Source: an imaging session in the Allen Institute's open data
# A few degrees of eye movement change which cortical cells report a picture

A mouse with its head fixed watches one photograph flash again and again. On the screen nothing changes. In the upper layers of its primary visual cortex, however, some cells fall silent and others take over, groups rise and fall against each other, and now and then the whole population surges. On a first day with new pictures, it is tempting to call all this learning.

In this mouse, a good part of it came from the eye. The eye kept jumping about four degrees sideways and sliding back, and that was enough to switch cells on and off. The circuit appeared to represent each picture as it fell on the retina at that moment, and to adapt to that particular view. Yet the mouse showed no sign of mistaking its own eye movements for changes in the world.

## The circuit and the task

Excitatory cells in layer 2/3 of primary visual cortex (V1) receive much of their visual drive from layer 4 and send their output to higher visual areas. Each responds to particular patterns in a small part of the visual field. Here 302 of them, 175 µm below the surface, were imaged with the calcium indicator GCaMP6f in a 111-day-old male mouse in the Allen Institute's Visual Behavior project.

A picture appeared for a quarter of a second every three quarters of a second, with grey in between. After a variable number of repeats it changed, and licking at the change earned water. Licking early postponed the change. Occasionally a flash was skipped. The mouse knew the task but had never seen these eight pictures. Other work shows that new pictures drive this layer more strongly than familiar ones (Garrett and colleagues, eLife, 2020).

For 42 minutes the mouse ran hard and caught 90% of 138 changes, typically licking after 0.4 seconds. It was also impulsive, licking early on two-thirds of trials and on 8 of 22 sham changes, where the picture stayed the same. Then it largely lost interest and caught 24% of the remaining 95 changes.

Below, population responses are summed calcium events, a proxy for spiking, expressed as multiples of the response to an ordinary repeat of the same picture. Events favour large bursts, so key results are also given as plain fluorescence. Eye angles assume a standard mouse eye and are approximate.

## Each picture recruits a few cells in a reliable order

Of the 302 cells, 218 responded to at least one picture, and 105 of those to only one. Summed over cells, the second-best picture evoked 21% of the response to the best, though in the typical cell it evoked about a third. An ordinary repeat produced a detectable event in only about seven cells, yet one flash was enough to identify the picture 92% of the time. Preferences were intermingled, with close neighbours sharing a favourite hardly more often than distant cells (15% against 13%).

Activity began about 70 ms after picture onset and peaked at 120 ms. Individual cells spread out around this peak: the midpoints of their responses ran from about 95 to 320 ms, in an order that held across separate trials (rank correlation 0.87). Fifteen cells did most of their firing after the picture had gone. No cell responded reliably to a skipped flash. One oddity, a cell that fired chiefly in the grey gaps, above all after one particular picture, produced 8% of all activity during the task.

Such sparseness is usual for this layer. It probably arises because few picture fragments match a cell's receptive field well enough to overcome inhibition. That would also make the cells sensitive to exactly where the picture lands.

## Eye position selects the responding cells

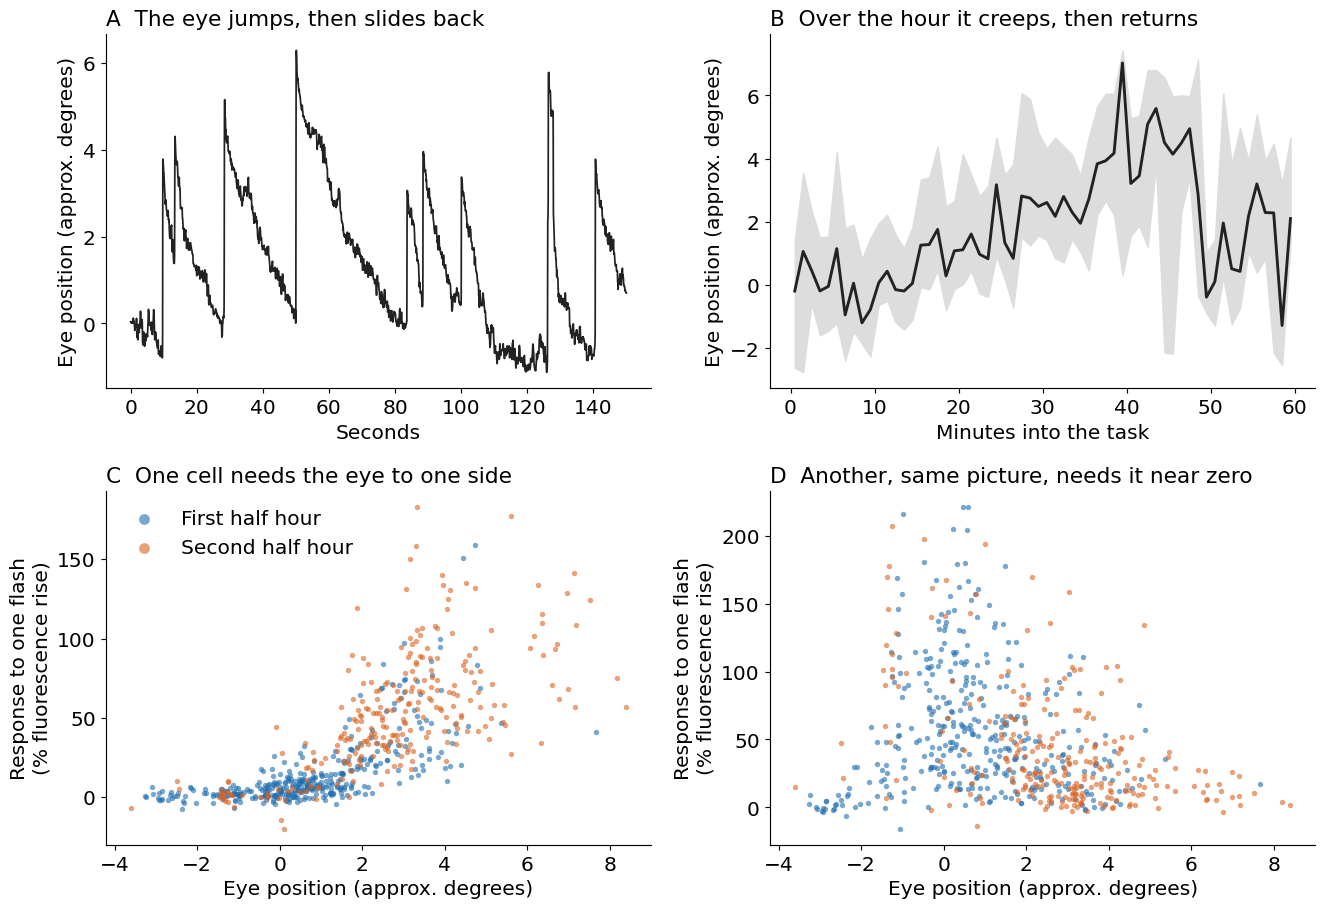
The eye moved in a sawtooth (panel A). While the mouse was working, it made about four saccades, or quick jumps, per minute, often as it sped up after licking. They measured about 4°, and 83% went in the same direction, usually followed by a slide back over many seconds. The resting position also crept sideways for 48 minutes and then returned partway (panel B, with the spread in grey).

These small movements had large effects. One cell brightened by 6% to its preferred picture with the eye at its starting position, and by 67% with the eye 4° to the side (panel C). Another cell, 76 µm away and preferring the same picture, fell from 74% to about 30% over the same shift, and to almost nothing with the eye 3° the other way (panel D). Both followed much the same curve in each half of the session.

These are clear examples of a common property. There were 408 pairings of a cell with a picture that drove it. In 37% of them the response followed eye position within single runs of repeats, where chance would give 5%. Among the 80 strongest pairings, those averaging more than a 5% rise in fluorescence, the share was 71%. The typical strong response changed 2.4-fold between eye positions about 5° apart.

Horizontal eye position predicted 16% of the flash-to-flash variance of strong responses, against 8% for pupil size and 4% for running and licking. Pupil size added almost nothing once the other factors were known. Most variance remained unexplained, particularly in weak responses.

The likely mechanism is simply that the picture slides across the receptive field, bringing an edge into or out of alignment. A signal about the eye's position in its socket, or a movement of the brain under the microscope, should push a given cell the same way whatever the picture. Instead, of 28 cells sensitive to eye position for two pictures, 12 preferred opposite directions for the two. Cells within 50 µm of each other disagreed 44% of the time, which also argues against a shared background glow.

## Groups that act together are largely sharing a view

Cells driven by the same picture were, on average, almost independent from flash to flash, with a correlation of 0.02. That average hid two opposed camps, which made up about an eighth of the pairs. Cells that favoured the same eye direction rose and fell together (0.15), and cells that favoured opposite directions alternated (−0.09).

Such camps could be assemblies that excite their own members and inhibit their rivals. But with eye movements accounted for, the two correlations shrank to about 0.05 and 0.01, although the faint average correlation remained. Accounting for running, licking and pupil size left the camps mostly intact. For six of the eight pictures, the strongest shared fluctuation tracked the eye closely (correlations of 0.68 to 0.87), although it held only 7–14% of the variance. For the other two it tracked time in the session.

The clearest groups here therefore need no connections between their members, only a common moving input. The small remainder could reflect local wiring. A 2026 preprint, "Active sensing explains cortical variability and improves visual information", goes further, attributing nearly all shared variability in marmoset V1 to small eye movements.

## The code drifts, and the eye explains up to half

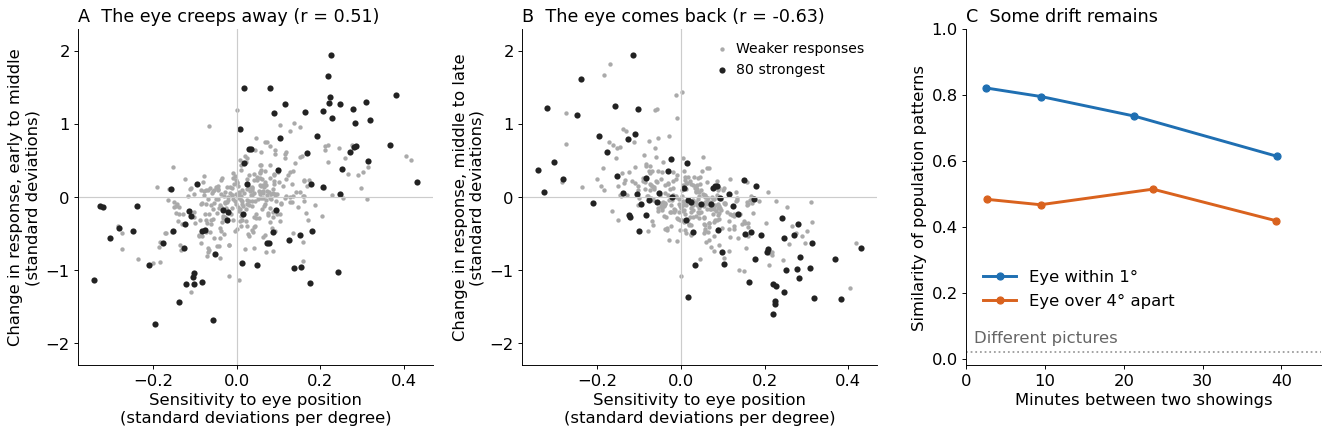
Between the first and last quarter of the hour, 27 of the 80 strong responses more than doubled and 28 fell by more than half. The summed response to repeats changed far less, falling by about a tenth in events and a quarter in fluorescence. Activity was mostly passing from some cells to others.

The eye's slow excursion offers a natural test. A cell's sensitivity to eye position over seconds predicted how its response changed over half an hour, as the eye crept about 3.5° away (correlation 0.51, panel A). At late moments when the eye was back near its starting position, the changes reversed (−0.63, panel B). Cells that seemed to have acquired a picture tended to lose it again. Steady learning or bleaching would not produce that reversal.

Eye position accounted for about half of the loss of similarity between population patterns over the first 48 minutes, and a quarter to a third over the whole hour. The rest persisted (panel C). With horizontal eye position matched to within 1°, two showings of a picture, each spanning several flashes, correlated at 0.82 when under five minutes apart, and at 0.61 when over half an hour apart. Still, a shift of more than 4° did more within five minutes, lowering similarity to 0.48. Different pictures stayed far apart throughout, at 0.02.

The remaining drift may be plasticity as the pictures become familiar, but this session cannot show that. The pupil grew by half in area and the mouse stopped working, and such changes of state are known to mimic drift (Sadeh and Clopath, eLife, 2022). The tissue also slid about 25 µm sideways, and response changes correlated weakly with changes in resting brightness (0.19), so a slow shift of focus may contribute.

## Adaptation takes one flash and lasts tens of seconds

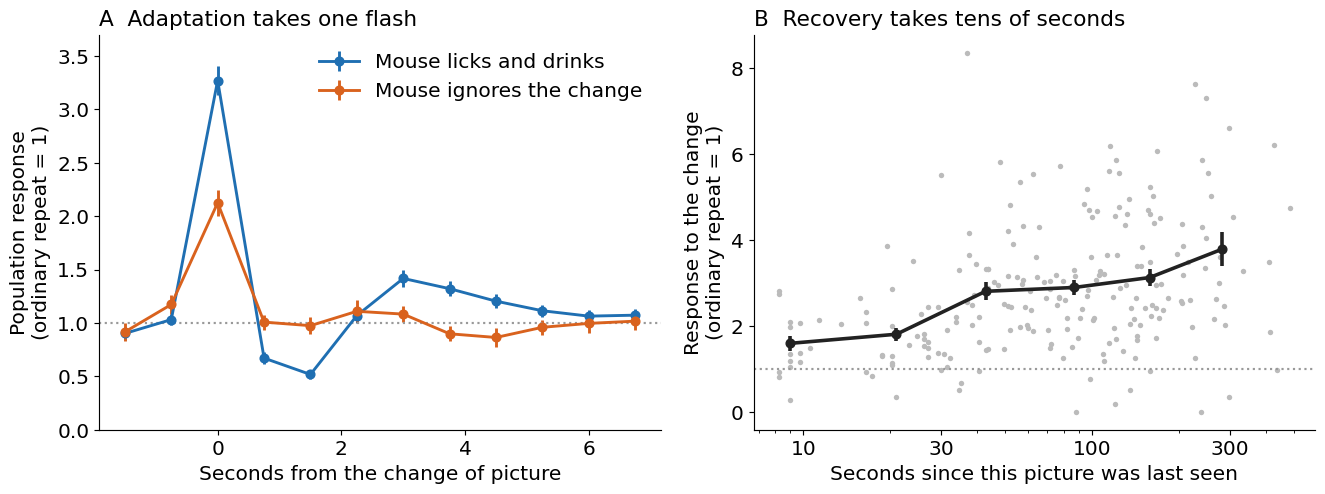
A changed picture evoked 2.8 times the response to a repeat (1.7 times in fluorescence) and recruited about 24 cells in place of seven. Of the responsive cells, 85% fired more to the change. Early and late responders both adapted. When the mouse ignored a change, mostly late in the session, drinking did not interfere, and the response was already down to the repeat level by the second flash (panel A, orange).

Recovery was much slower (panel B). A picture that returned within 30 seconds evoked 1.7 times the repeat response. After 30 to 120 seconds it evoked 2.8 times, and after longer absences 3.3 times. Other pictures filled these intervals, so the pathway held a trace of one specific picture while responding to others. The effect survived allowance for time in the session, running, pupil size and eye position. In fluorescence the three values were 1.3, 1.8 and 1.8, so the secure part is a memory lasting about half a minute. It was clear while the mouse worked and uncertain on missed changes.

Depression of recently used synapses is the usual explanation for such adaptation. A model of this task uses synapses that recover with a time constant of 1.5 seconds (Hu and colleagues, PLoS Computational Biology, 2021). A fast process of that kind fits the rebound seen here after a single skipped flash, to 1.5 times the repeat response. It would be over long before a picture could return, at least eight seconds later. These cells, or their inputs, appear to have a second, slower process, perhaps a longer-lived synaptic depression or a slow potassium current.

The response to change also shrank over the hour, from 3.8 in the first quarter to 2.2 in the last. Fading novelty and fading interest could each explain this.

## A saccade seems to undo some adaptation, with no sign of extra licks

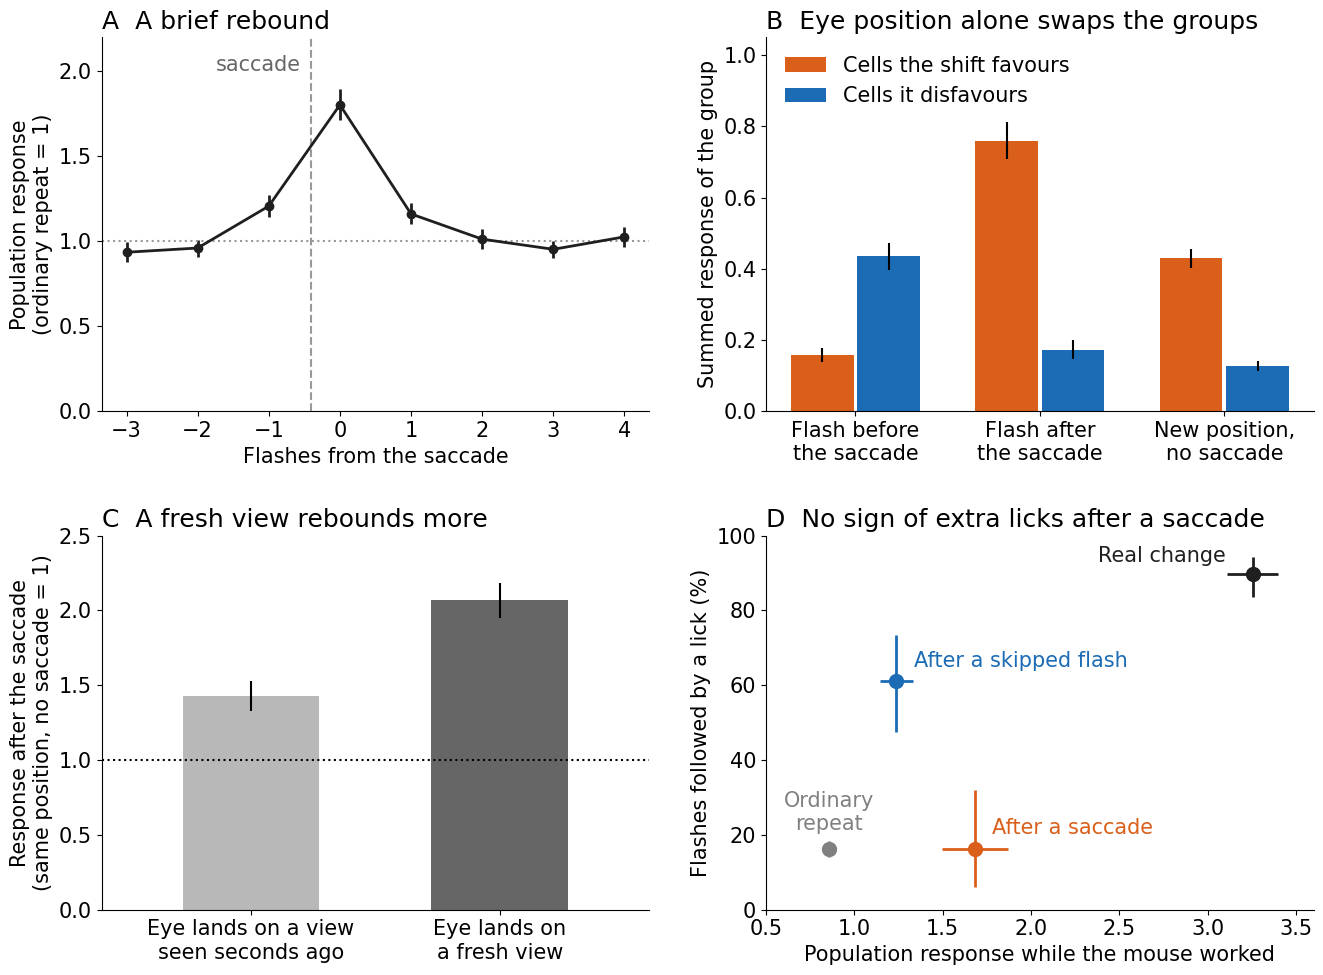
If adaptation belongs to the inputs used by one view of a picture, moving the eye should expose fresh inputs. After 180 saccades made during the grey gap, the next flash of the unchanged picture evoked 1.8 times the usual response (1.3 in fluorescence). One flash later most of this rebound had gone (panel A). The new view was not simply a better stimulus, nor was speeding up the cause: flashes seen from the same position, with similar running but no recent saccade, evoked an ordinary response. Against such flashes, saccades in both directions gave a similar rebound.

A saccade also changed which cells responded (panel B). Cells favoured by the new eye position increased their response nearly fivefold, while cells favoured by the old position dropped to 40%. Much of this exchange reflects position alone, which without a recent saccade gave 2.7-fold and about 30%. The rebound came on top, mostly in the cells that the new view drove.

The best evidence for adaptation is that the rebound depended on what the eye had just seen (panel C). When 115 saccades landed at least 1.5° from every view of the previous ten flashes, the response was 2.1 times that of matched flashes. When 65 saccades of similar size returned to a recent view, it was only 1.4 times. In fluorescence the values were 1.4 and 1.1.

Mouse V1 is known to receive a non-visual saccade signal from the pulvinar nucleus of the thalamus (Miura and Scanziani, Nature, 2022). Saccades on a blank screen added only about a sixth of a repeat response, too little to supply the rebound directly. Such a signal could still amplify visual responses, but that would not readily explain the advantage of a fresh view.

The rebound poses a problem for the animal. If it detected changes by a surge in V1, it should lick after its own saccades. There was no sign of this (panel D). While working, and at least two seconds after its last lick, it licked after 16% of ordinary repeats and after 6 of 37 repeats that followed a saccade, also 16%. Yet it licked after 36 of 59 flashes that followed a skipped flash, or 61%, although these evoked no larger a response (1.2 against 1.7, and about equal in fluorescence). It also caught 28 of the 33 real changes that evoked less than twice the repeat response. Its false alarms on ordinary repeats came with no extra activity.

The size of the response in this patch therefore does not by itself determine the decision. The saccade sample is small, and a lick rate as high as a third cannot be excluded. One guess is that later areas discount a surge that follows an eye movement. Another is that they pool over enough space for a 4° shift not to count as new.

## Stopping to drink mutes the cells more clearly than losing interest

After each caught change the mouse braked from about 35 cm/s almost to a halt and drank. The next two flashes evoked only 0.7 and 0.5 of the usual response (about 0.8 in fluorescence). Three seconds after the change, as the mouse set off again, the response overshot to 1.4 (the blue curve in the adaptation figure). Saccades were common at that moment, but most of the overshoot occurred without them. Missed changes produced neither dip nor overshoot.

Stopping probably explains much of the dip. Late in the session, standing still without licking gave a response of 0.7, against 0.9 when running. Locomotion is known to raise visual gain in V1, though a separate effect of reward, or of slight brain movement on braking, remains possible.

Losing interest left the picture code largely intact. Population activity identified the new picture on 97% of missed changes and 99% of caught ones. Caught changes did evoke more events (3.3 against 2.1), but most misses came late. With time accounted for, about half of that difference remained in events and none in fluorescence. The late failures most likely arose beyond this circuit, in the will to respond.

## What this session suggests

These results come from one patch of cortex in one mouse, whose sawtooth eye movements may be unusual, and there is no familiar-picture day here for comparison. Within those limits, layer 2/3 behaved like a sparse set of detectors fixed to the retina, each weakened for tens of seconds by use. That arrangement gives a strong signal when the world changes, and a similar, smaller one when the eye moves. Telling the two apart seems to take more than the amount of activity in this patch.

